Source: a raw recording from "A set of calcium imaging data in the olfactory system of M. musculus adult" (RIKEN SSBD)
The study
The authors use in vivo two-photon GCaMP imaging at several stages of the adult mouse olfactory system, comparing activity during nasal airflow with activity during odors at several dilutions.

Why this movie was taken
It is one trial of a series that includes odor and increased-airflow trials. The label 'aa2000' is read as amyl acetate 1:2000. The tissue is olfactory bulb glomeruli; that the signal is from mitral/tufted cell dendrites is inferred, and the GCaMP variant is not recorded. Artificial sniffing, one cycle per 0.6 s, is also inferred. Both panels show the same 461 x 24 µm strip (0.66 µm per pixel, enlarged 3x). Top, gray: fluorescence, lightly smoothed. Bottom: dF/F against the mean of 36-41 s (4 µm blur, detector offset not subtracted): black no change, red +30%, yellow +80%, white +150% or more, blue -25%, cyan -50%. 271 frames, 0.103 s apart, each the mean of 3 scans, cover 36.0-63.9 s of a 70 s recording. Stimulus times are not recorded; onset near 43 s is only inferred from sampled trials of the series. No motion or bleaching correction, so drift or dimming may appear as dF/F.

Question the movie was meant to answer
Does fluorescence in the strip change during the trial, and if so when, where and in which direction?

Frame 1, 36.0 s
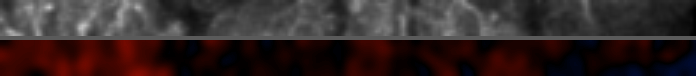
The strip crosses the glomerular layer of an adult mouse olfactory bulb, where axons of olfactory sensory neurons expressing the same receptor converge on the dendritic tufts of mitral and tufted cells. Odor-driven glutamate release depolarizes the tufts, calcium enters and GCaMP brightens, while periglomerular and short-axon cells restrain both the axon terminals and the tufts. In other work, sensory neurons also respond to airflow itself, so each sniff can drive glomeruli without added odor. This trial probably delivers amyl acetate at 1:2000 over artificial sniffing, and asks which glomeruli are excited, suppressed or unaffected.

For now the network is probably in its pre-odor state, with ongoing rather than evoked activity. Bright, branching processes, presumably dendrites, fill several patches that are probably glomeruli, separated by dim gaps that could be interglomerular borders or vessels. The tufts in the brightest patch, at one end of the strip, sit modestly above their own 36-41 s mean, by less than about 30%; most others are near theirs, and the dim opposite end is slightly below. That regional elevation could be one phase of sniff-coupled calcium, but a single frame cannot separate this from spontaneous activity, slow drift or dimming.

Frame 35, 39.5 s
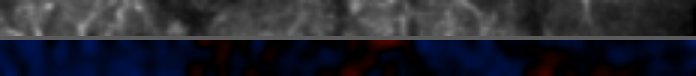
The glomeruli are already being driven in rhythm: tuft calcium rises and falls about every 0.6 s, as expected if each artificial sniff brings a small volley from airflow-sensitive sensory axons. Tufts in the brightest patch, at the end of the strip, swing by about 15% from trough to crest, for instance from about 11% above their mean at 37.9 s to 11% below it at 39.4 s. The arched-process patch swings by about 10-20%, and the inner part of the dimmer patch beyond the dark gap follows almost in step with the end patch. Most of the broad patch between the arched and end patches hardly takes part, so airflow input differs between glomeruli.

There is no sustained excitation or suppression, and each dip below the mean is the trough of a cycle, not evidence of inhibition. The processes stay in place laterally. A breathing-linked focal movement could add to the rhythm, but it should not spare one broad patch between rhythmic neighbors.

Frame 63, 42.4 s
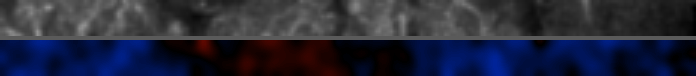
Odor-evoked activity is still not apparent, and the sniff-linked rhythm simply continues, with the end patch and the arched-process patch nearly in phase. Both dip near 40.0 s, rise near 41.5 s and fall again by 42.4 s, each swing staying within about 10% of the mean; over many cycles the arched tufts lag the end patch by only about 40 ms. Such a small lag could come from differences in sensory axon activation or in the mix of mitral and tufted dendrites; in other work, mitral and tufted cells prefer different sniff phases (PMC6030445).

The broad patch between them does something different. It rises slowly by about 5% around 39.9 s and about 4% around 42.3 s, but it does not follow the sniffs and is uncorrelated with the end patch, so these look like slow spontaneous events, not an opposite sniff phase. Only its side nearest the arched patch swings weakly with the sniff, slightly ahead of the others. The last dip in the end patch matches earlier troughs and is not odor-driven suppression.

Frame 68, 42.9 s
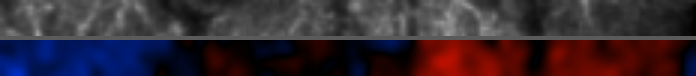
Two glomerular patches are now abruptly excited, possibly by the first odor-laden sniff. The tufts around the arched process stay about 7% below their baseline through 42.8 s, then reach about 15-20% above it at 42.9 s. The dimmer patch beyond the dark gap jumps from near baseline to about 10% in the same 0.1 s step. The gap between them barely changes, and the processes brighten in place, favoring calcium entry over a lateral shift. Such a fast, joint rise probably reflects a synchronous volley of glutamate from sensory axons in both patches.

The end patch instead keeps its ordinary sniff cycle, with a weak crest at 42.6-42.7 s and a trough of about 10% at 42.9 s. The two excited patches therefore rise before the end patch's next upswing, ahead of their usual near-synchrony with it. Its dip is no deeper than earlier troughs and does not show lateral inhibition. The timing matches the inferred onset, but one time point cannot separate odor drive from a strong airflow response.

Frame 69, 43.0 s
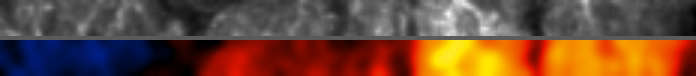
The excited tufts take in more calcium within a single 0.1 s step, and the response now far exceeds the earlier fluctuations. The arched-process tufts climb from about 16% to about 70% above baseline, near 90% in their most active parts, and now outshine the end patch. The dimmer patch beyond the gap reaches about 55-60%. This favors a strong evoked volley, probably the first odor-laden sniff, although airflow remains possible. Continued glutamate release and dendritic spiking could drive the rise, while GCaMP's own lag delays its peak. Because the detector offset is not subtracted, dF/F is probably underestimated in the dimmer patch, so its smaller value need not mean weaker input.

The broad middle patch also rises, by about 15-20% on average and nearly 30% in places, so it joins within 0.1 s but more weakly. The end patch stays about 8% below baseline, at an ordinary cycle trough. Its input is therefore probably not engaged yet, and suppression is still undemonstrated.

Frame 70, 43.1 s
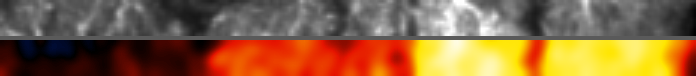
The evoked response is still building and now includes a third glomerular patch. Tufts in the arched-process patch climb from about 80% to well over 100% above baseline, and those in the dimmer patch reach about 80-100%, so calcium entry still outpaces clearance. The broad middle patch, near 30% at most a step ago, is now about 30-50% up across its whole width. Because its far side rises as much as the side next to the arched patch, stray light from that neighbor is an unlikely sole cause. Its sensory axons are probably recruited later or more weakly, as lower receptor affinity could produce, although stronger local inhibition could also limit it.

The end patch recovers from its dip to about baseline, with faint positive areas. This could be delayed drive or just its usual sniff-phase upswing, and it argues against sustained suppression so far. The gap's smaller rise may come from out-of-focus neuropil.

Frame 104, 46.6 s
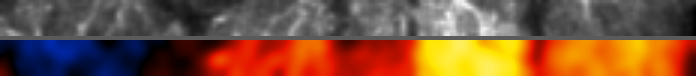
The glomeruli reach their strongest response at 43.8 s and then decline while every sniff still adds a calcium pulse. Arched-process tufts average about 150% above baseline at the peak, then swing by about 35-45% each 0.6 s, with crests falling to about 110% by 46.8 s; the moment at 46.6 s, near 90%, lies close to a trough. The patch beyond the gap falls from about 120% to crests near 80%. Persistence over nearly 3 s needs continued sensory input, while receptor adaptation or periglomerular inhibition could weaken it. In another trial of the same strip with only increased airflow, the arched patch reaches about 40% and the middle patches less than 10%, so airflow alone is an unlikely cause of this response.

I treated the broad middle patch as one unit, but its two sides, separated by a dim border, peak at about 90% and 60%, so it probably holds two glomeruli with different drive.

The end patch is briefly recruited, reaching about 28%, then returns by about 46 s to cycling around its baseline. Its dips at 46.0 and 46.6 s are cycle troughs between crests near 8%, so lateral inhibition is not indicated.

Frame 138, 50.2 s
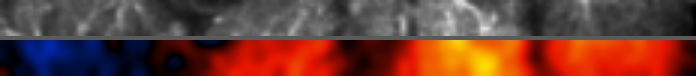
The glomeruli keep following each sniff while the level beneath the swings sinks at different rates, which suggests that each has its own balance of sensory drive and inhibition. Averaged over a sniff, arched-process tufts ease from about 97% to 78% above baseline, with swings of about 30-45% on top. The patch beyond the gap falls from about 68% to 46%. No abrupt step marks weakening odor input: the apparent falls are the troughs that follow each crest.

The two middle glomeruli separate further. The one nearer the arched patch sinks from a sniff average of about 25% to 16% and touches about 9% at its trough at 50.2 s, whereas its neighbor holds about 34%. Relative to their peaks, the weaker middle glomerulus has lost most and the arched patch least. Stronger adaptation or local inhibition could explain this.

The end patch swings from about 8% below to 9% above baseline and averages close to zero. It is therefore neither excited nor suppressed on average, although its sniff-coupled input continues.

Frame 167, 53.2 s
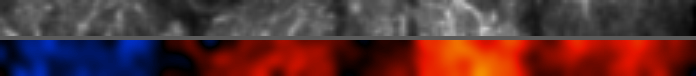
The glomeruli are still driven by each sniff, and the average response wanes slowly beneath a steady rhythm. Arched-process tufts swing between crests of about 80-90% and troughs falling from about 58% to 41%, so their sniff average eases from about 78% to 62%. The patch beyond the gap sinks from about 46% to 32%, the more active middle glomerulus from about 34% to 26%, and its weaker neighbor from about 16% to 11%. Receptor adaptation is a likely cause; in other work, reduced glomerular responses after prolonged odor came mainly from the sensory neurons, not from their synapses (PMC4585128).

The arched patch now crests slightly before the end patch, by about 25 ms, where before the odor it lagged by about 40 ms. Stronger odor drive could bring its tufts to threshold earlier in each sniff.

The end patch keeps cycling about 7% either side of baseline and averages near it. Its dips, such as about 10% at 52.5 s, are troughs of that cycle and recover within 0.3 s, so they do not show sustained suppression.

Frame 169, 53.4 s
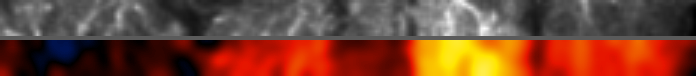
The glomeruli are taking in calcium from a fresh sniff, because all the patches rise together within 0.2 s. Arched-process tufts climb from about 41% to 76% above baseline in two consecutive steps. The patch beyond the gap goes from about 20% to 35%, the more active middle glomerulus from about 18% to 29%, and its weaker neighbor from about 6% to 14%. Each sniff probably still brings a synchronized glutamate volley, so sensory axons have not lost their drive after more than 10 s.

The end patch rises from about 10% below baseline to slightly above it, its usual swing. Shared airflow-coupled input explains this more simply than release from inhibition. The processes stay in place laterally; a shared focal shift could contribute, but the rise is several times larger in the odor-excited patches than it was before the odor.

This upswing is as large as the preceding one, so each volley keeps its strength even though the sniff-averaged level has fallen. Calcium is therefore not simply fading: a phasic drive persists on a weaker sustained component.

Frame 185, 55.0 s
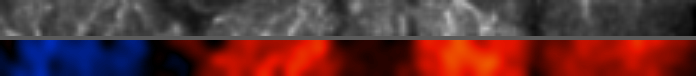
The glomeruli remain strongly driven, with a calcium crest at every sniff. Arched-process tufts crest at about 80% at 53.5 s, 84% at 54.0 s and 88% at 54.7 s, with troughs near 45-48% between them, so the 0.6 s rhythm is plain. The more active middle glomerulus crests at about 40%, 39% and then 50%. Drive is therefore not declining up to 54.7 s and may even strengthen slightly, as a random or airflow-related variation could produce.

The fall after the last crest goes further than usual. By 55.0 s the arched tufts are at about 34%, below every earlier trough in this response, and the patch beyond the gap is near 20%. A deeper pause between sniffs or the first sign of lost odor drive would look the same.

The end patch crests about 8-10% above baseline at 54.6-54.7 s and sinks about 10% below it at 55.0 s, an ordinary cycle. Its near-synchrony with the excited patches argues against simple reciprocal lateral inhibition; shared airflow-coupled input fits better.

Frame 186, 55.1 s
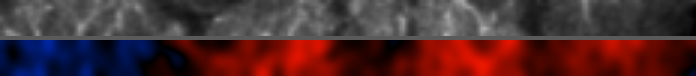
The odor-excited tufts are still clearing calcium, past the point where the rhythm should turn upward. Arched-process tufts fall from about 34% to 22% above baseline, the more active middle glomerulus from about 25% to 18%, and the patch beyond the gap from about 20% to 14%. A pause in glutamate release, with calcium extrusion and GCaMP unbinding, could produce this fall; odor offset or stronger inhibition would begin the same way.

The end patch does not follow. It has passed its trough and recovers from about 10% to 7% below baseline, beginning its next sniff-coupled upswing. Sniffing airflow therefore seems to continue while the excited tufts fail to rise with it, which favors loss of odor drive over a mere pause between sniffs. This split also makes uniform dimming an unlikely cause, although a focal shift could affect patches unequally.

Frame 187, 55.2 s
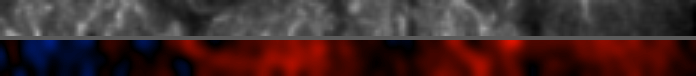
The arched-process tufts lose drive faster than their neighbors, so the response is not just shrinking uniformly. They fall from about 22% to 11% above baseline on average, with a few branches still near 20%. The more active middle glomerulus slips only to about 14%, so the most strongly excited glomerulus no longer leads. The patch beyond the gap is near 8-11%, and the weaker middle glomerulus is close to baseline.

The end patch is on its upswing, from about 7% to 2% below baseline, so a sniff is probably arriving, yet the odor-excited tufts keep falling through it. Before this, they rose with every such upswing. Odor-driven glutamate release has therefore probably stopped, letting calcium extrusion and GCaMP unbinding dominate. The end patch's recovery needs no waning inhibition; it fits its own sniff phase.

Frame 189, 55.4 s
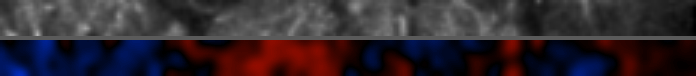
The odor-excited glomeruli have now missed a whole sniff-linked upswing, so odor drive has probably stopped after some 12 s. Arched-process tufts fall from about 11% above baseline to about baseline, leaving mainly a narrow band beside the dark gap near 10%, up to 20% in spots. The patch beyond the gap loses its roughly 10%, and its inner side dips about 4% below baseline. With little new glutamate release, calcium extrusion and GCaMP unbinding would dominate.

The more active middle glomerulus holds at about 12%, so the response does not end uniformly. Residual sensory release or slower calcium clearance could sustain it.

The end patch did take that upswing, cresting near baseline at 55.3 s before sinking again to about 6% below. Its crest is lower than the usual 5-10% above baseline, so airflow-coupled input continues but the level beneath it is falling too.

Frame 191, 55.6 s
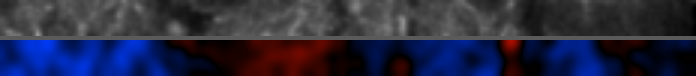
The glomeruli that led the response now sink below their pre-odor calcium level, so the odor response is giving way to an undershoot. Arched-process tufts go from around baseline to about 10% below it in two consecutive steps, and the inner part of the patch beyond the gap reaches about 11% below. The weaker middle glomerulus is only slightly below baseline. Because the reference includes airflow-driven activity, lingering inhibition or depressed sensory release could lower calcium this way. Bleaching is too slow to explain the 0.2 s fall; a focal shift is not.

The end patch drops from about 6% to 16% below baseline. This is a sniff-cycle trough, but deeper than the earlier ones near 6-11%, so the level beneath its rhythm has fallen as well, although the odor excited it only briefly.

The more active middle glomerulus falls from about 12% to 7%, still above baseline, which fits slow calcium clearance. The narrow band beside the gap also remains slightly positive, perhaps a separate process with slower clearance.

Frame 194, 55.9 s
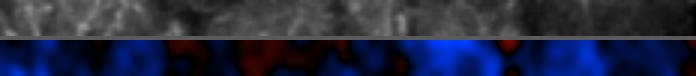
The glomeruli part ways: the one the odor had excited most keeps sinking while the end patch rises with the sniff. Arched-process tufts go from about 10% to 16% below baseline on average, over 20% in places, and the patch beyond the gap reaches about 14% below on its inner side and 6% on its outer side. The end patch instead recovers from about 16% to 7% below, mostly in one step at 55.8 s. Uniform dimming cannot explain this split.

The end patch's troughs at 55.0 and 55.6 s continue the 0.6 s rhythm, so airflow still drives it. The strongly excited patches may miss that drive because their sensory axons are adapted or their tufts remain inhibited, although an unequal focal shift remains possible.

The more active middle glomerulus is back near baseline, and the band beside the gap keeps fading, consistent with residual calcium clearing.

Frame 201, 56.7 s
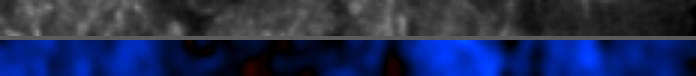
The end patch keeps cycling while the glomerulus most excited by the odor stays low, so the two now differ in rhythm as well as level. End-patch tufts are about 17% below baseline at 56.1 s, 7% below by 56.5 s, then start down again. With the troughs near 55.0 and 55.6 s, this makes three about 0.6 s apart. Its crests no longer reach baseline, so its average level has also fallen by about 10%.

Arched-process tufts sink smoothly from about 16% to 21% below baseline through this cycle, with almost no swing, although they swung by 10-20% before the odor. This favors lost airflow drive through adapted sensory axons or lasting inhibition of the tufts. A sustained focal offset could lower them too, but their neighbors keep their contrast. The patch beyond the gap is about 18% below on its inner side and 11% on its outer side.

The more active middle glomerulus settles at baseline, consistent with calcium clearance. The narrow band beside the gap fades gradually, to about 9% below by 56.7 s, as a separate, slowly clearing process would.

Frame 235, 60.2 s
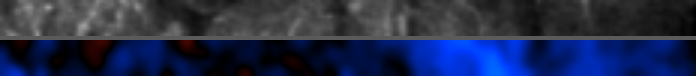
The undershoot persists in the glomerulus most excited by the odor: arched-process tufts stay about 22-24% below baseline, nearing 30% at their deepest, and their sniff-linked swing is almost gone. This has lasted more than 4 s, too long for GCaMP decay alone. Adapted sensory axons fit; in other work, habituation after prolonged odor was mainly peripheral and took minutes to recover (PMC4585128). Lasting network inhibition also fits, but GABA-B inhibition of the axon terminals is a weaker candidate, since blocking it left most mitral/tufted suppression intact (PMC8578712).

End-patch tufts still swing by about 12% every 0.6 s, around a level that recovers only from about 12% to 7% below baseline. In the airflow-only trial of this strip, the end patch sinks as far after about 56 s, whereas the arched patch sinks half as deep and keeps more than half its swing. The end patch's dip therefore needs no odor, while the extra depth and lost rhythm in the arched patch probably do.

The patch beyond the gap stays about 11-16% below and keeps a weak swing. The more active middle glomerulus stays near baseline despite its strong response, so excitation alone does not set undershoot depth.

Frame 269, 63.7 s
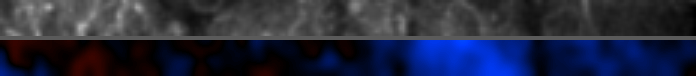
The odor-excited glomerulus has still not recovered its pre-odor calcium level. Arched-process tufts stay about 19-24% below baseline to 63.7 s, about 8 s after the response ended, and their sniff-linked swing remains only about a seventh of its pre-odor size. The patch beyond the gap begins to recover: its inner side eases from about 16% to 11% below baseline over a sniff, and its swing regains strength. Slow recovery of adapted sensory axons or sustained network inhibition would fit. The processes hold position laterally, but a lasting focal offset remains possible.

End-patch tufts keep their 0.6 s cycle, with crests near baseline or up to 3% above it and troughs near 14% below. Their average level, about 6% below baseline, has risen from about 10% below soon after the response, so recovery is partial. The more active middle glomerulus rises slowly by about 5-7% at 61.5-61.7 s and returns near baseline, like its slow events before the odor. Recovery is therefore glomerulus-specific, which uniform bleaching could not produce.

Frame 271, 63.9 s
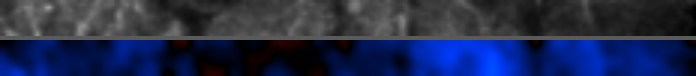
The end patch is in the falling phase of another sniff-coupled calcium cycle, while the odor-excited glomerulus stays in its undershoot. End-patch tufts drop from about 2% above baseline to about 9% below it in two consecutive 0.1 s steps. A lull in airflow-driven glutamate release, with calcium extrusion and GCaMP unbinding, would produce this fall, and it matches the earlier cycles in size. The fall does not undo the partial recovery, because it is one ordinary cycle around a level still about 6% below baseline.

Arched-process tufts barely change at about 19-21% below baseline, again without a comparable swing, which fits reduced airflow drive from adapted axons or sustained inhibition. The inner side of the patch beyond the gap slips from about 7% to 15% below, in step with the end patch, so this is its returning sniff rhythm and not a failed recovery. The more active middle glomerulus stays near baseline, arguing against uniform dimming. The movie ends without showing how long the undershoot lasts.

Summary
In the olfactory bulb, sensory axons release glutamate onto glomerular tufts, presumably mitral/tufted dendrites, and GCaMP reports the resulting calcium. From 36.0 to 42.8 s the end, arched and beyond-gap patches already rose and fell every 0.6 s, by about 5-20%, probably with each artificial sniff; the more active middle glomerulus did not. At 42.9 s the arched patch and the patch beyond the gap rose abruptly, and the two middle glomeruli followed within 0.1 s. The response peaked at 43.8 s, near 150% in the arched patch, 120% beyond the gap, 90% and 60% in the middle glomeruli. Its sniff average then sank at different rates while each sniff added a pulse, about 35-45% in the arched patch. After the crest at 54.7 s the excited patches missed the next upswing and reached baseline by about 55.4 s, probably because odor drive ended. The arched patch then stayed about 20-24% low to 63.9 s, almost without rhythm. The end patch was excited only briefly, to about 28%, cycled around baseline until 55 s, then around a level about 10% below, partly recovering to 6% below.

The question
Fluorescence clearly changes. Four glomerular regions brighten from 42.9-43.0 s, strongest in the arched patch and the patch beyond the gap (frame at 43.1 s), and stay up until about 55 s. It then reverses: by 55.6 s the arched patch, the inner part of the patch beyond the gap and the end patch are below baseline, and they remain so on average at 63.9 s, deepest in the arched patch. The end patch is not suppressed during the response; its repeated dips there are sniff-cycle troughs. In one airflow-only trial of the same strip, the arched patch reaches about 40% and the middle glomeruli less than 10%, so most of this excitation is probably due to odor. That trial also ends with a dip, as deep in the end patch and half as deep in the arched patch, so the decrease is only partly odor-specific. Lateral movement is below 0.2 µm, but focus and bleaching are uncorrected and stimulus times are not recorded.

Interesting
1. Undershoot depth does not simply follow excitation. The arched patch stays low for over 8 s, but the more active middle glomerulus, which reached about 90%, returns to baseline. That glomerulus also had almost no sniff rhythm beforehand, so it may have had little airflow drive to lose. Confidence is fair in the difference, lower in the cause. Test with repeated volumetric trials, imaging sensory axons and tufts separately.

2. After the response the arched patch keeps only about a seventh of its sniff swing, while the end patch keeps nearly all of it. After airflow alone the arched patch keeps more than half. Odor may temporarily uncouple a glomerulus from airflow. Confidence is moderate, from one trial each. Test by varying odor duration and sniff rate, with and without blocking inhibition.

3. During the response the arched patch shifts earlier in the sniff by about 60 ms relative to the end patch, from lagging by about 40 ms to leading by about 25 ms; in the airflow-only trial it keeps lagging. Odor may advance its sniff phase. Confidence is moderate, since the shift repeats across the response but is shorter than one frame and could partly reflect indicator kinetics. Test with faster imaging across concentrations.

